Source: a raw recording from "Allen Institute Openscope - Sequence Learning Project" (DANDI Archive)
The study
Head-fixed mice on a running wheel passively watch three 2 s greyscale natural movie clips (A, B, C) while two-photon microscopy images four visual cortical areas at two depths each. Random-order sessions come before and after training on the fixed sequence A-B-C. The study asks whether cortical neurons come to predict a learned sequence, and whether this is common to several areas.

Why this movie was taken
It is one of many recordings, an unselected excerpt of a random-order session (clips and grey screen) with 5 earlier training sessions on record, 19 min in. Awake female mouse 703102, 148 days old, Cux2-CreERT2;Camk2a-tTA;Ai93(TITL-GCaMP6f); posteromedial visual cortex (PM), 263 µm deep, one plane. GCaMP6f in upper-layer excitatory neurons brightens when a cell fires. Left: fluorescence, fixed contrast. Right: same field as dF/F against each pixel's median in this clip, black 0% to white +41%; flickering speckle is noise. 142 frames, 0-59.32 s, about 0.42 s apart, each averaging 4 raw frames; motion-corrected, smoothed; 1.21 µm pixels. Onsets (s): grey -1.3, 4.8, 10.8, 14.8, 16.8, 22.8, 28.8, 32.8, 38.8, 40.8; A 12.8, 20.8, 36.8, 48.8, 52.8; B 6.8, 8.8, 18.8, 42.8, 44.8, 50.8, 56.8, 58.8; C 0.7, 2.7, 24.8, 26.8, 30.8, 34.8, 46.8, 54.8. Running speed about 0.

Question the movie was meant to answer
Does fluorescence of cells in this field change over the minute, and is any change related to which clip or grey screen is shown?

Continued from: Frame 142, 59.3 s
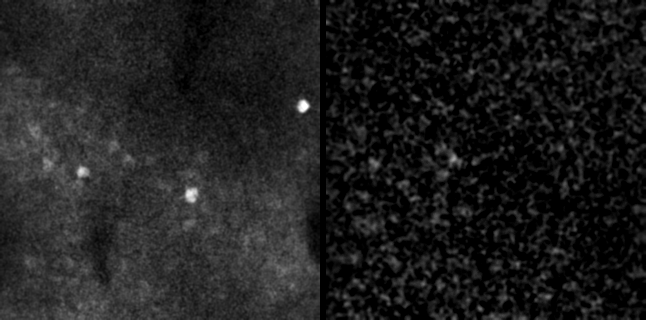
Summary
Layer 2/3 excitatory neurons in PM combine visual and recurrent cortical input. Spikes admit calcium, which brightens GCaMP6f; the signal fades as calcium is cleared.

This population fired sparsely, passing activity among small groups. Brief bursts marked early and late C (0.8, 4.2 s), then scattered cells fired together in grey at 11.8 s. A largely different set followed by 12.6 s. Another grey group built up by 17.7 s and waned by 18.5 s.

Near-silence around 26.1 s ended when a lower-right neuron burst at 26.9 s; its neighbour dominated by 27.8 s. Activity moved to the upper left by 35.3 s, and a further grey group fired at 39.5 s. Three cells around the bright left soma fired early in C at 47.1 s. Three separated neurons were strong during A at 50.1 s, then dropped out one by one by 53.0 s. Left-flank cells fired in B at 57.6-58.5 s before near-silence at 59.3 s.

Most bursts faded within about a second, but some cells stayed active longer, probably through repeated spiking. Diffuse fluorescence rose early in every B, rose and then fell within most Cs, and was low through most of A.

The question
Yes, fluorescence changes, and part of the change is related to the clip. Individual cells clearly change: compare the strong somata at 12.6, 26.9 and 50.1 s with weak activity at 0.0 and 59.3 s. For most cells no stable relation to A, B, C or grey is shown. Strong groups appeared in several greys (11.8, 17.7, 39.5 s) with largely different members, though one left-flank cell fired in three early greys; other greys had weaker or no joint events. The lower-right cell of 26.9 s was also active in grey at 12.6 and 29.0 s.

Two signals do follow the clips. One neuron just above and right of the bright left soma rose at the end of all five As. The diffuse signal follows clip and time within clip, which together account for about half of its variation (about a fifth when clip labels are shuffled). Five to eight presentations per clip are too few to exclude selectivity in other cells, and one session cannot show prediction or a training effect.

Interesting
1. The late-A neuron rose about 0.2 s before the clip ended, whatever came next (14.7, 22.7, 38.7, 50.5, 54.7 s; faint at 50.5 s), more weakly late in several Cs, and not late in B or grey. In a training recording of this mouse six days earlier, the matching position rose late in all ten As; one day later, at a slightly different depth, it did not clearly do so. Such brief movie-fields are common in AM and PM (PMC10619982), so the end of A probably drives it. After A-B-C training, anticipation of B could look the same. Confidence in the timing is high, in the cause low. Recordings before training would separate the two. Its neighbours, about 23 and 47 µm away (12.6 and 59.3 s), are different cells.

2. Scattered cells fired jointly in unchanging grey in a stationary mouse, and diffuse fluorescence rose with them at 11.8 and 17.7 s. Recurrent bursts or arousal shifts could recruit them. I am confident in the co-activity, not the cause. Pupil and face recordings, matched to population activity across all four areas, would help; shuffled timing would test for chance coincidence.

3. The B-minus-A difference in diffuse signal is larger in bright, cell-rich tissue than in dark, vessel-shadowed tissue, here and in the training recording. Uniform monitor light alone would not do that, so neuropil probably contributes; moderate confidence. Imaging with the laser off during the clips would measure the light leak.

4. Three somata stayed bright throughout without comparable dF/F events. Strong expression, altered calcium handling or sustained firing could explain this; I am moderately confident of a standing difference. Check nuclear filling, compare sessions and record targeted cells electrically.

